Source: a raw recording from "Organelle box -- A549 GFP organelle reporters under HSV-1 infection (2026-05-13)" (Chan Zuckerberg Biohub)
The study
Live A549 human lung adenocarcinoma cells, each well carrying one GFP-tagged organelle marker, were left uninfected or given mCherry-tagged herpes simplex virus 1 (HSV-1) at MOI 3 and imaged on a spinning-disk confocal every 3 h.

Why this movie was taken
It is one of 16 fields from infected well C2 with the MAP4 marker; 8 uninfected fields come from well D2. The collection records organelle markers with and without virus; nobody chose this field for what it shows. Four panels show the same field: top left, GFP-MAP4 (microtubules), a maximum projection that may not span the cells' whole depth; top right, label-free phase, one plane; bottom left, viral mCherry, which fills infected cells, one plane; bottom right, Hoechst (DNA), one plane. There are 8 frames, at 0, 3, 6, 9, 12, 15, 18 and 21 h after virus addition; 0.352 µm per pixel. Contrast is fixed, with gamma 0.7 for fluorescence; the brightest parts can saturate. Bleaching, drift and focus are uncorrected. Cells can move, divide or detach unseen between frames. Fields of one well may overlap and are not independent replicates.

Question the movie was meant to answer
After HSV-1 is added, do the microtubule marker, cell shape, viral mCherry and DNA stain change over 21 h, and if so when and in which cells?

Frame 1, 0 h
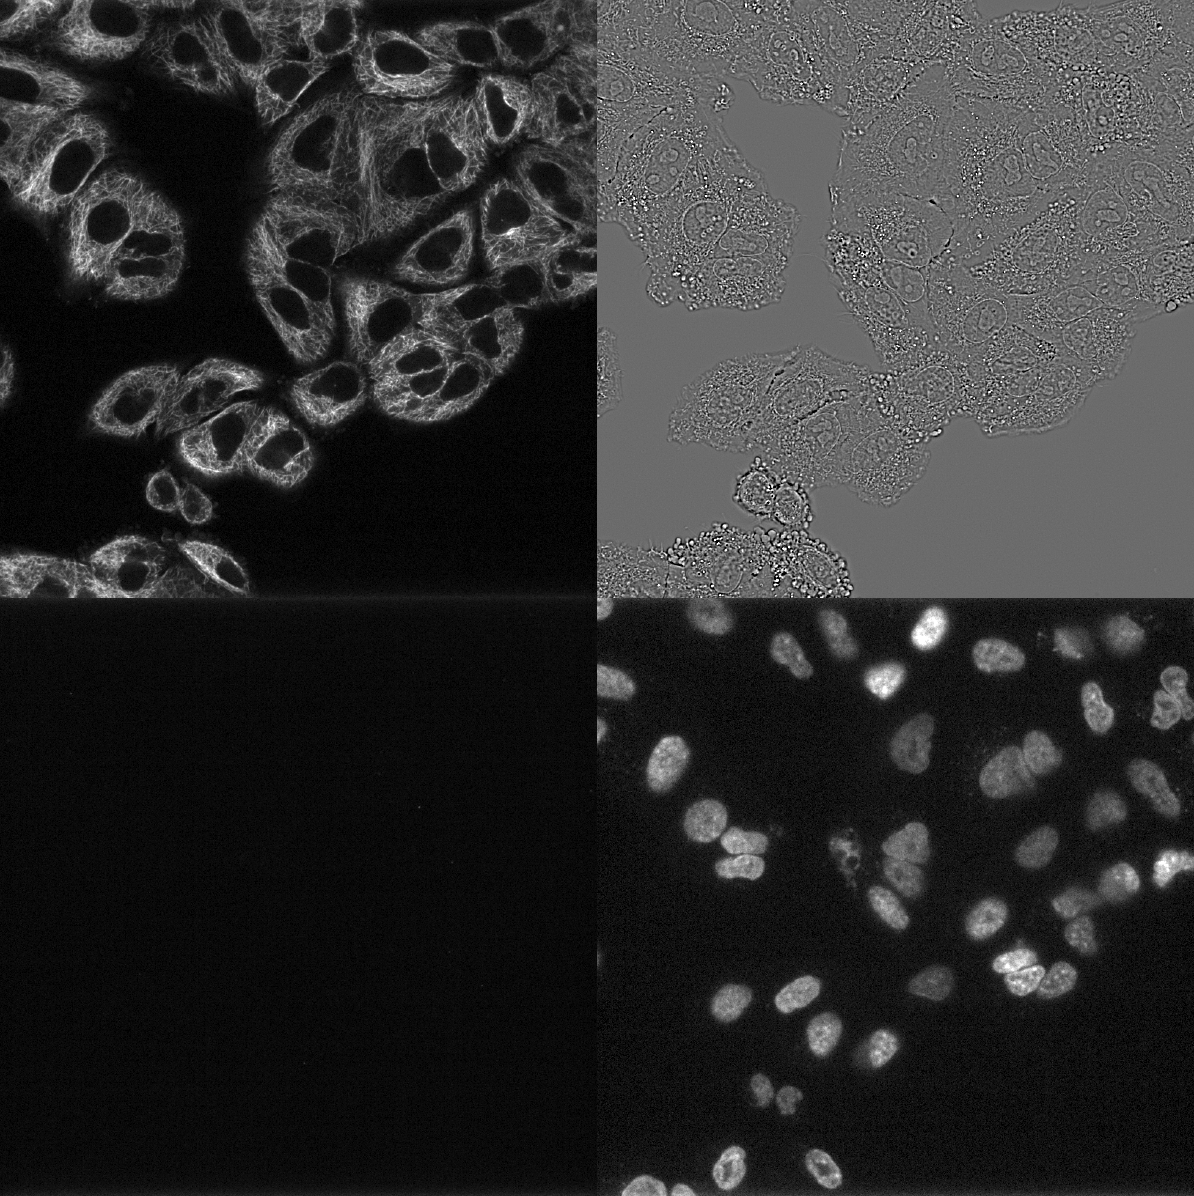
These A549 cells are lung epithelial cells growing as flat islands, and the experiment asks how their microtubule system fares as HSV-1 takes over. MAP4 binds along microtubules and stabilises them, so GFP-MAP4 reports the tracks that carry organelles and help maintain cell shape. In other work, incoming HSV-1 capsids ride these tracks by dynein to the nuclear pores and release their DNA into the nucleus. Viral transcription and replication there then displace host chromatin, and infected cells often round up. At MOI 3, most cells could receive virus if the titre holds for this line, though not in synchrony.

At 0 h the cells show no sign of viral gene expression: mCherry is at background, and its few faint specks cannot be told from noise or particles. This dark baseline does not show whether virus has bound or entered. The microtubules form dense meshes of fine filaments around the nuclei and out into the spread cytoplasm. Most nuclei are smooth ovals with textured DNA, and phase shows nucleoli within many. Cells already differ in MAP4 and Hoechst brightness, and several nuclei are lobed or tightly paired. Two small, rounded neighbours below the central group are probably recent daughters, so rounding alone will not identify infection.

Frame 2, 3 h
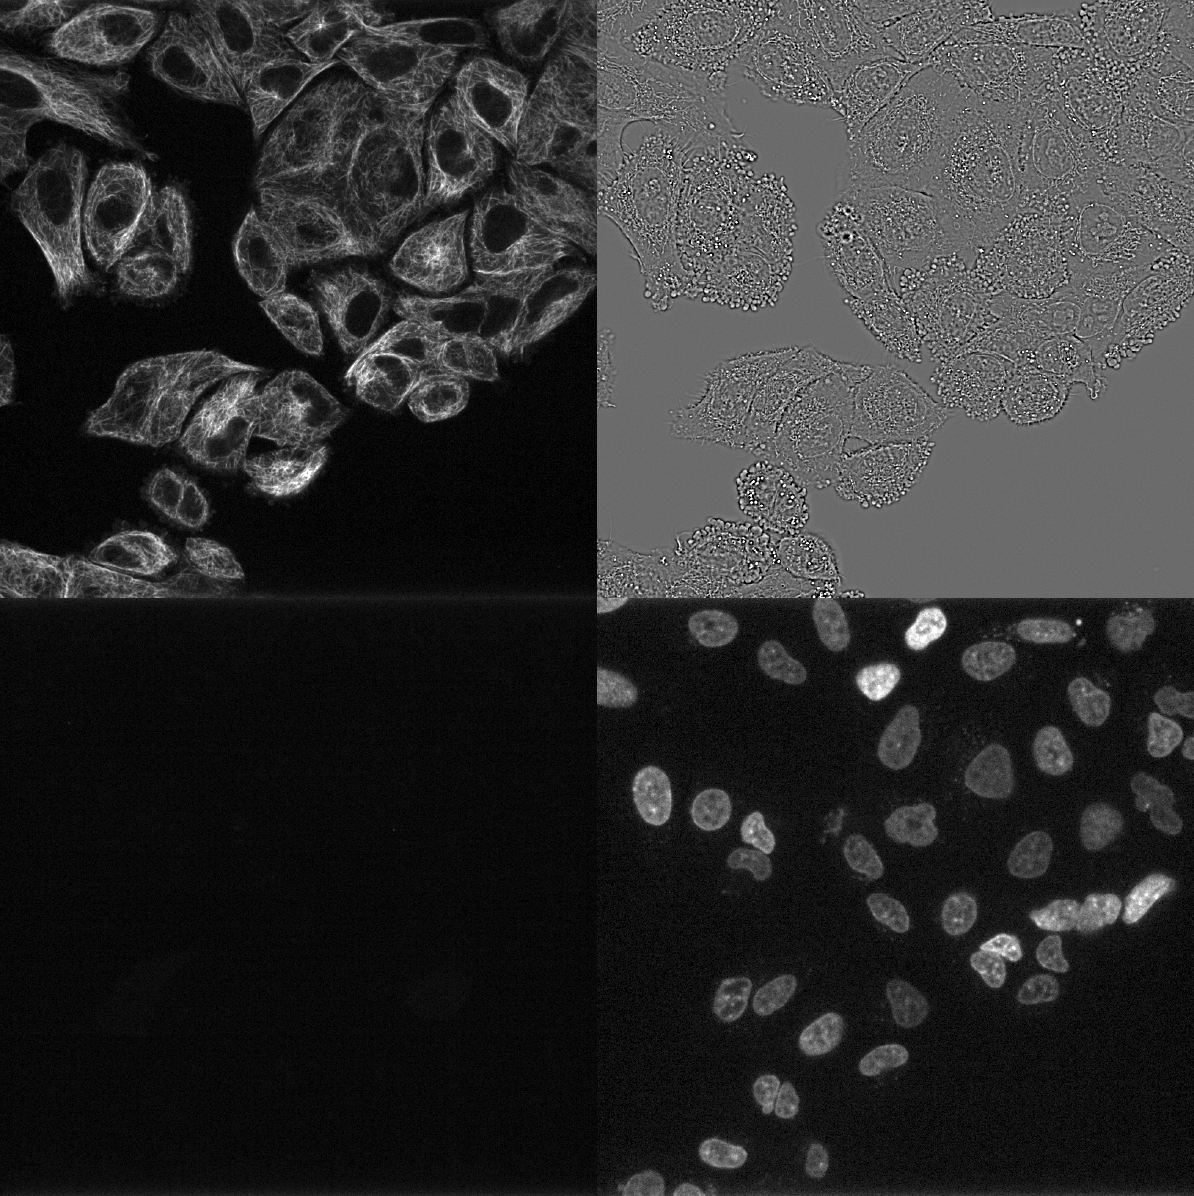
The cells are still remodelling mainly as motile epithelial cells, but viral gene expression has already begun in at least two of them. One cell at the left end of the lower island and one rounded cell at the lower tip of the main island carry a faint mCherry haze. It fills their outlines and rises above background by roughly five and nine times the field's own variation, while neighbours stay flat. In other work, HSV-1 makes its first immediate-early proteins by about this time, and fluorescent reporters lag behind them, so these two are probably the earliest-infected cells.

The microtubule network remains intact while neighbours shift and reshape. MAP4 filaments now cross several nuclei, and one central cell shows a radial array, probably centred on its centrosome. Crisper nuclear rims and spots in Hoechst probably reflect focus, so neither they nor the filled-in nuclear shadows show a viral effect.

The small pair remains compact with its nuclei pressed together; failure to respread by 3 h makes recent division less certain.

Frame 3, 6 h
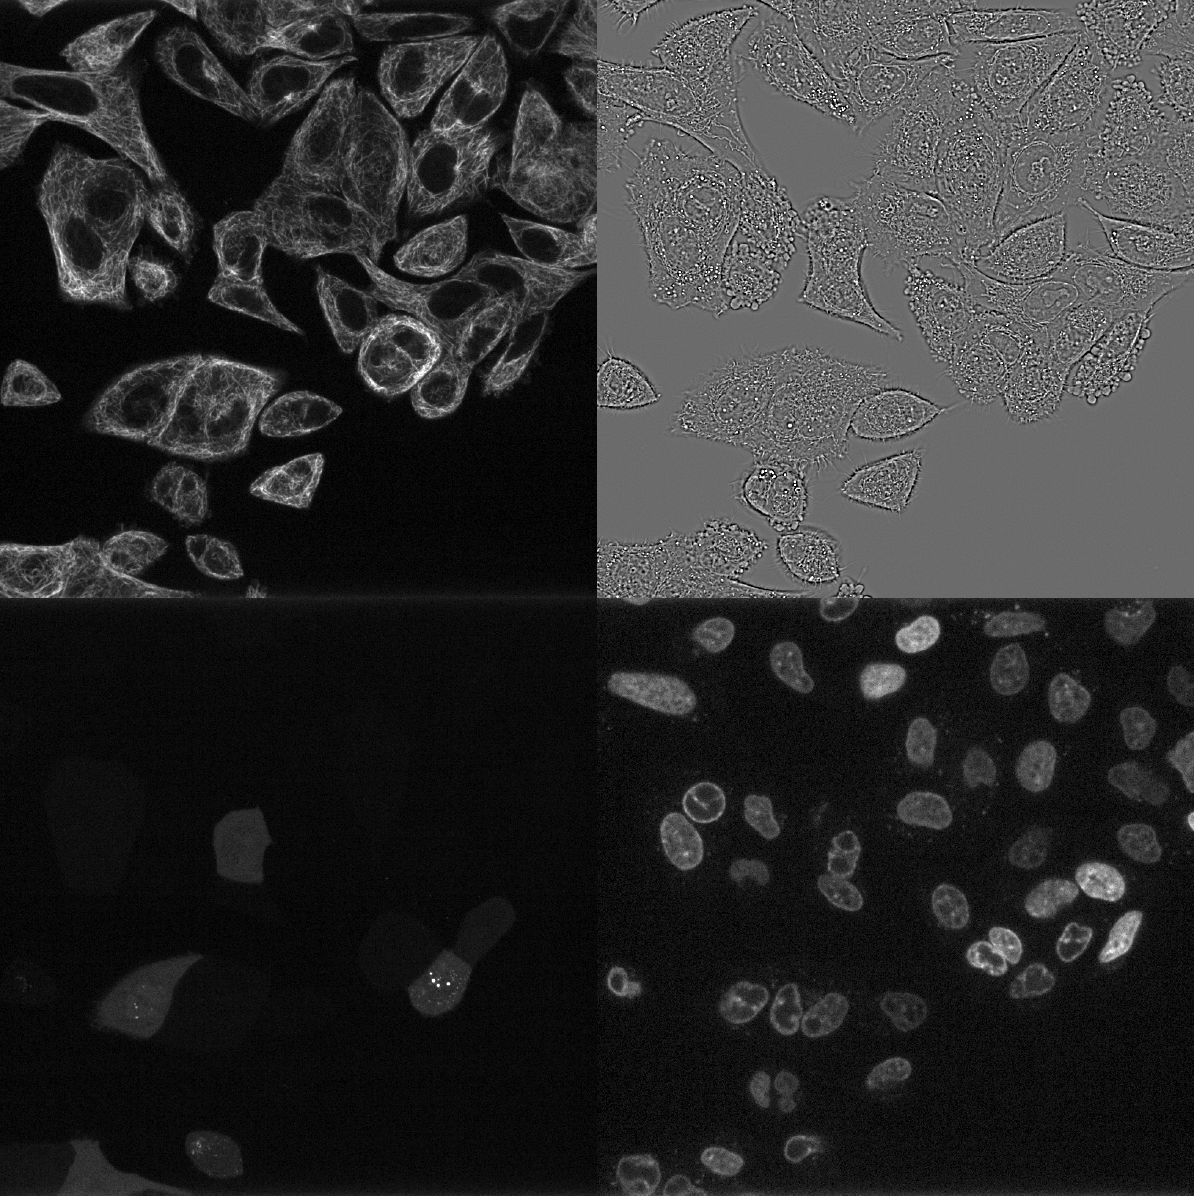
HSV-1 is now expressing its genes, unevenly from cell to cell, and some infected cells have probably begun to fuse. mCherry fills about half a dozen cells, with fainter neighbours; both cells with a trace at 3 h have brightened strongly. At the left, two cells that were parted by a MAP4-free gap at 3 h now share one microtubule outline and one even, faint mCherry level around two nuclei. One of these nuclei is hollow and the other still textured, so nuclei in one cytoplasm need not be at the same stage. The dim cell of the lower island likewise holds two nuclei that lay in separate cells. HSV-1 glycoproteins that serve entry can also fuse cells (PMC5334651).

Hoechst-poor hollows, with host DNA pushed to the rim or into bars, appear in eight of ten measurable mCherry-positive nuclei but one of 27 negative ones. Viral replication compartments displacing chromatin would produce this, and a focus effect would not follow mCherry. mCherry puncta overlie the nucleus of the cell at the main island's tip; their identity is unknown.

Microtubules mostly persist. One rounded, weakly positive cell with two nuclei has a bright MAP4 band at its edge, suggesting bundling or thickening by rounding. Compact mCherry-negative cells also appear, so shape still cannot diagnose infection.

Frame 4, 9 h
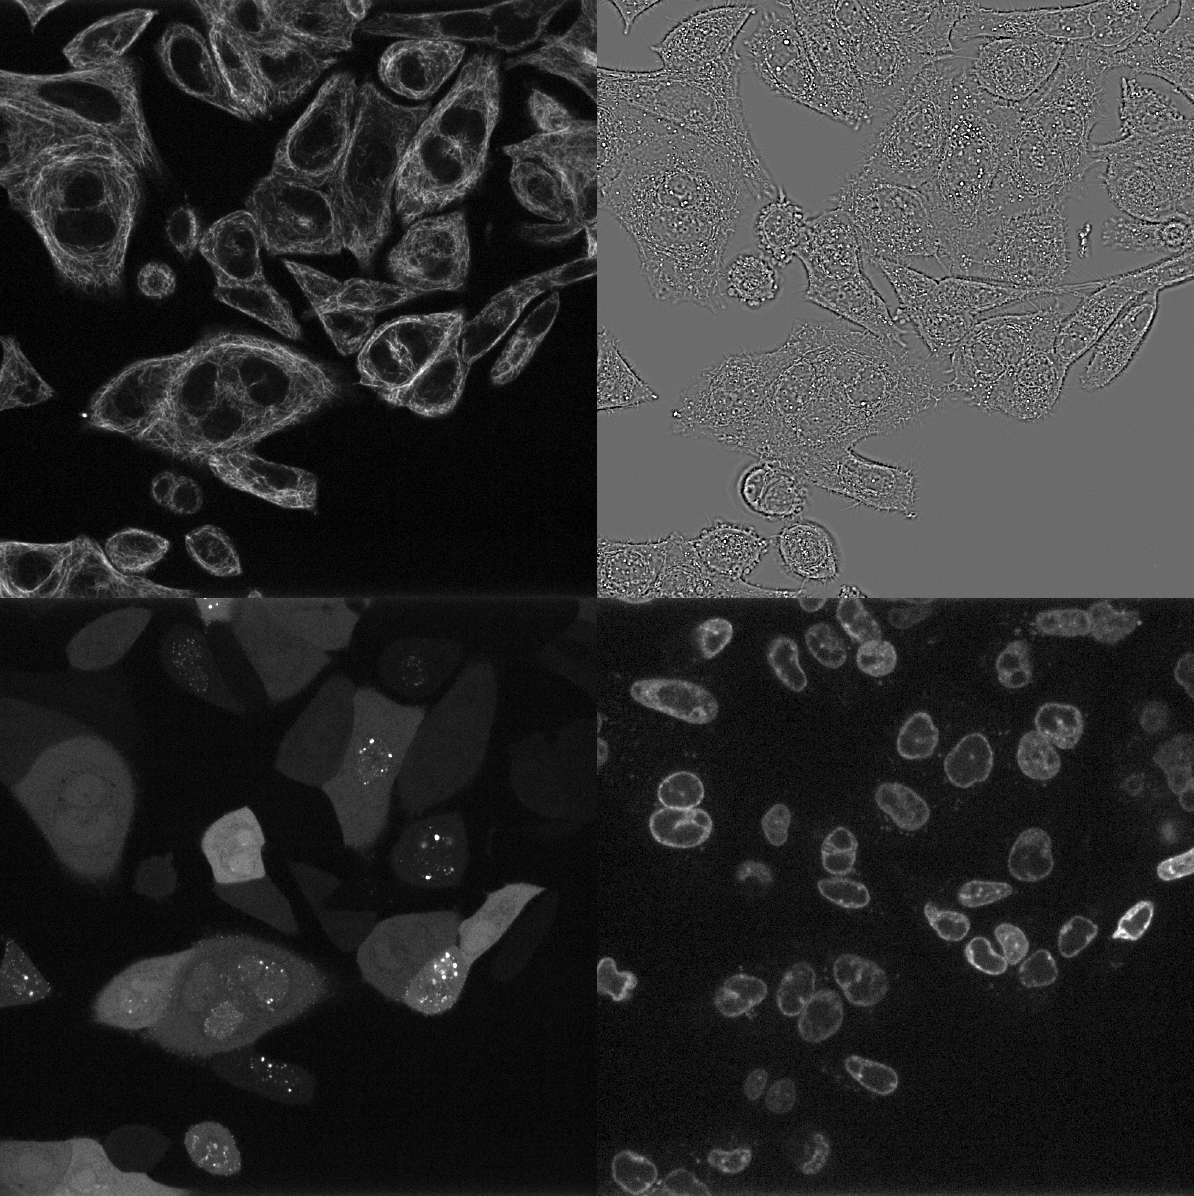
HSV-1 gene expression has become widespread: mCherry now fills most cells, still unevenly, and the cells that were positive at 6 h are much brighter. Hollow, rim-stained nuclei have also become common, about a third of those measurable, so host chromatin is probably yielding to viral replication compartments across the field. Many nuclei also gain mCherry puncta, including some in cells with little diffuse signal. The puncta could be sites of viral assembly, but that depends on which protein carries the tag.

More neighbours have probably fused. In the lower island, the spindle cell that stood apart at 6 h has gone. The large cell now holds a third nucleus, with nearly even mCherry around all three and no MAP4 border between them. The triangular cell that lay below has moved against it but keeps its own outline and much dimmer mCherry. Two upper-right cells, separate at 6 h, now share one MAP4 outline and one mCherry level, with microtubules radiating from between their nuclei. HSV-1 glycoproteins could drive this, although overlap or unseen movement remains possible.

Microtubules persist, often curving around nuclei. The rounded binucleate cell has respread as its mCherry rose and its edge band weakened, so rounding is not a one-way result of infection.

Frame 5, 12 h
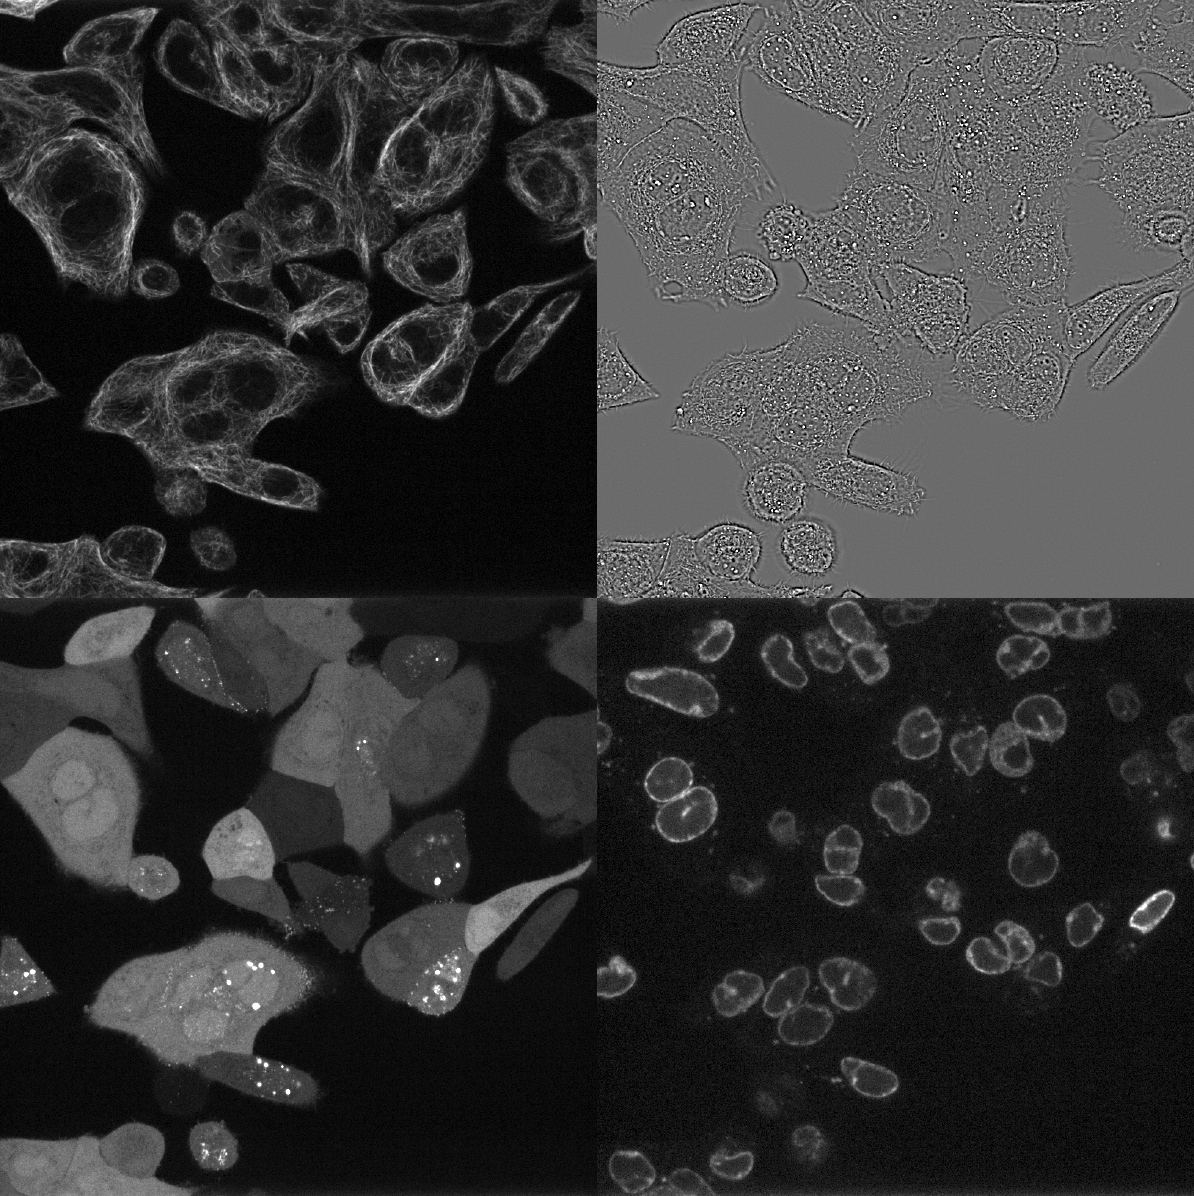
The infected cells are now moving into a later stage across the field: host chromatin lies at the rim in most nuclei while viral protein keeps rising. About two-thirds of measurable nuclei are hollow, up from a third at 9 h. The large binucleate cell's two nuclei have gained about 30% in combined section area since 6 h and now exceed its cytoplasm in mCherry. In other cells, nuclei enlarge as replication compartments expand (PMC6832731).

The three-nucleus cell and the upper-right paired-nucleus cell remain undivided, which favours fusion over brief overlap. Other candidates are weaker. The mCherry step at the lower island's left cell has shrunk to about a tenth, but both sides rose, so separate catch-up could explain it. Two central neighbours have not evened out: the formerly dimmer one has overtaken the central strip beside it, which mixing alone cannot do.

Puncta, mainly nuclear at 9 h, also line some cell contacts and margins. They may be particles leaving the cell, if the tag is on a virion protein. Microtubules persist but are gathering into bundles along the border of that central pair and around the binucleate cell's edge. One punctate cell at the bottom has rounded, its MAP4 dimming, while the compact pair remains nearly mCherry-negative.

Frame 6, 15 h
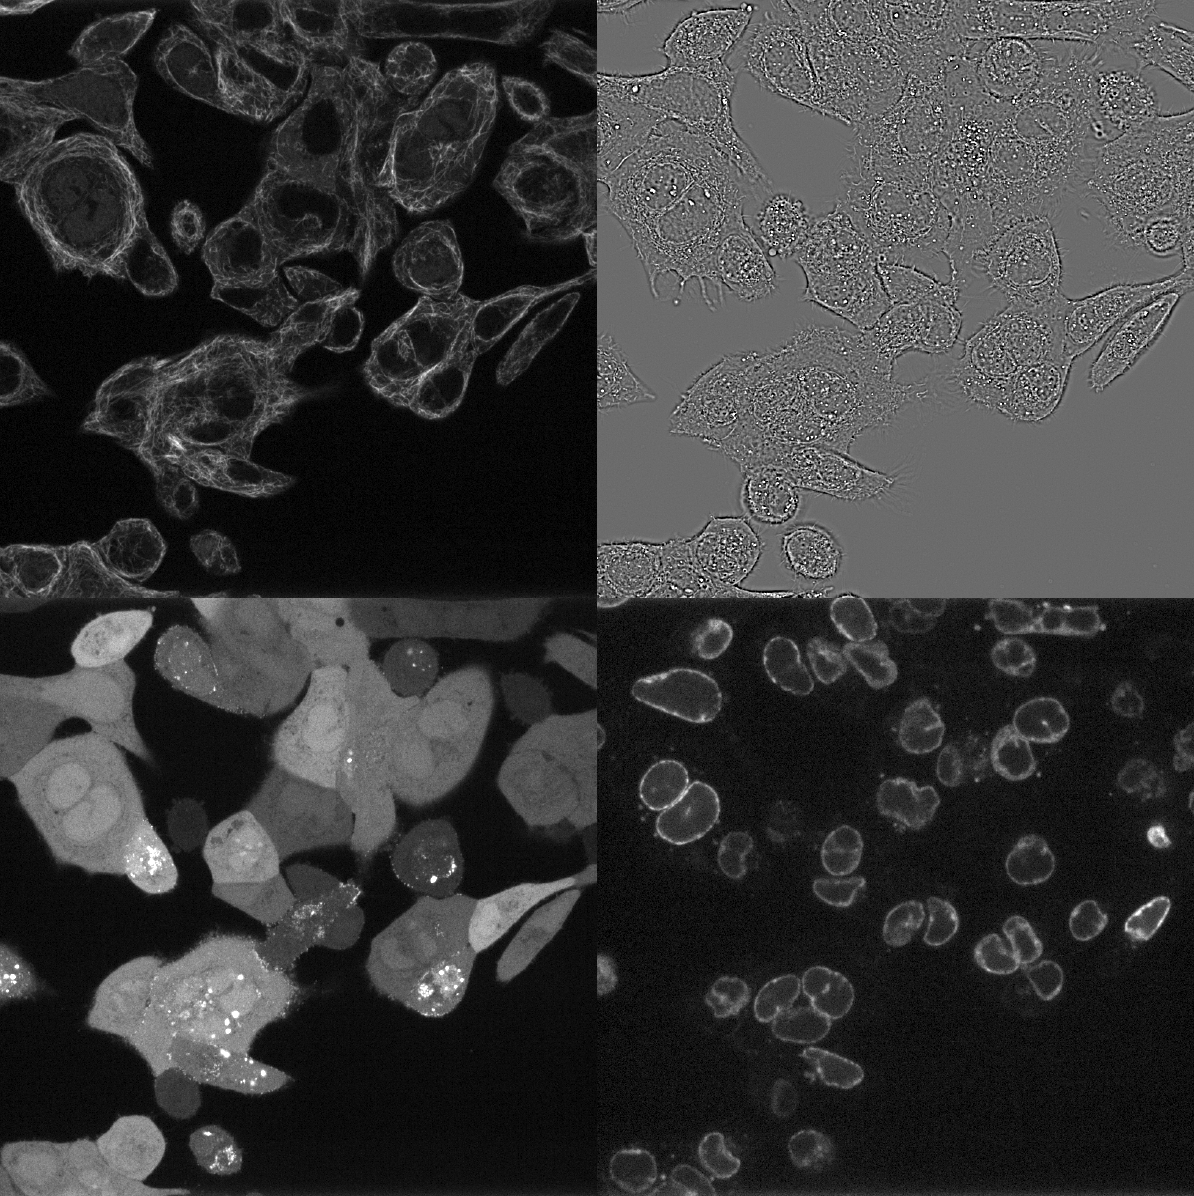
Infection is still spreading to the lagging cells, while in advanced cells MAP4 is coming off its fine filaments. Nearly all cells now carry mCherry, including compact cells that were almost negative at 12 h. The small cell beside the large binucleate cell has spread, brightened and filled with puncta, whereas two punctate cells at the upper and middle right have rounded.

In the binucleate cell, MAP4 filaments now ring the nuclei while a smooth MAP4 haze lies within both nuclear outlines, three to four times brighter than at 12 h. The rounded middle-right cell and the upper-right paired-nucleus cell gain similar haze. Unbound MAP4 may therefore be entering nuclei, although a projection could add signal from above or below. The brightest central cell does the reverse: its cytoplasmic mesh gives way to a smooth haze but its nucleus stays dark. That nucleus is brighter than its cytoplasm in mCherry, so leakage between channels cannot explain the pattern. Several more nuclei now exceed their cytoplasm in mCherry.

This central cell is now about a third brighter in mCherry than the strip beside it, so the two have not mixed. The strip's right-hand neighbour has nearly caught up with it, but a faint darker line still marks their border; fusion is possible there, not shown.

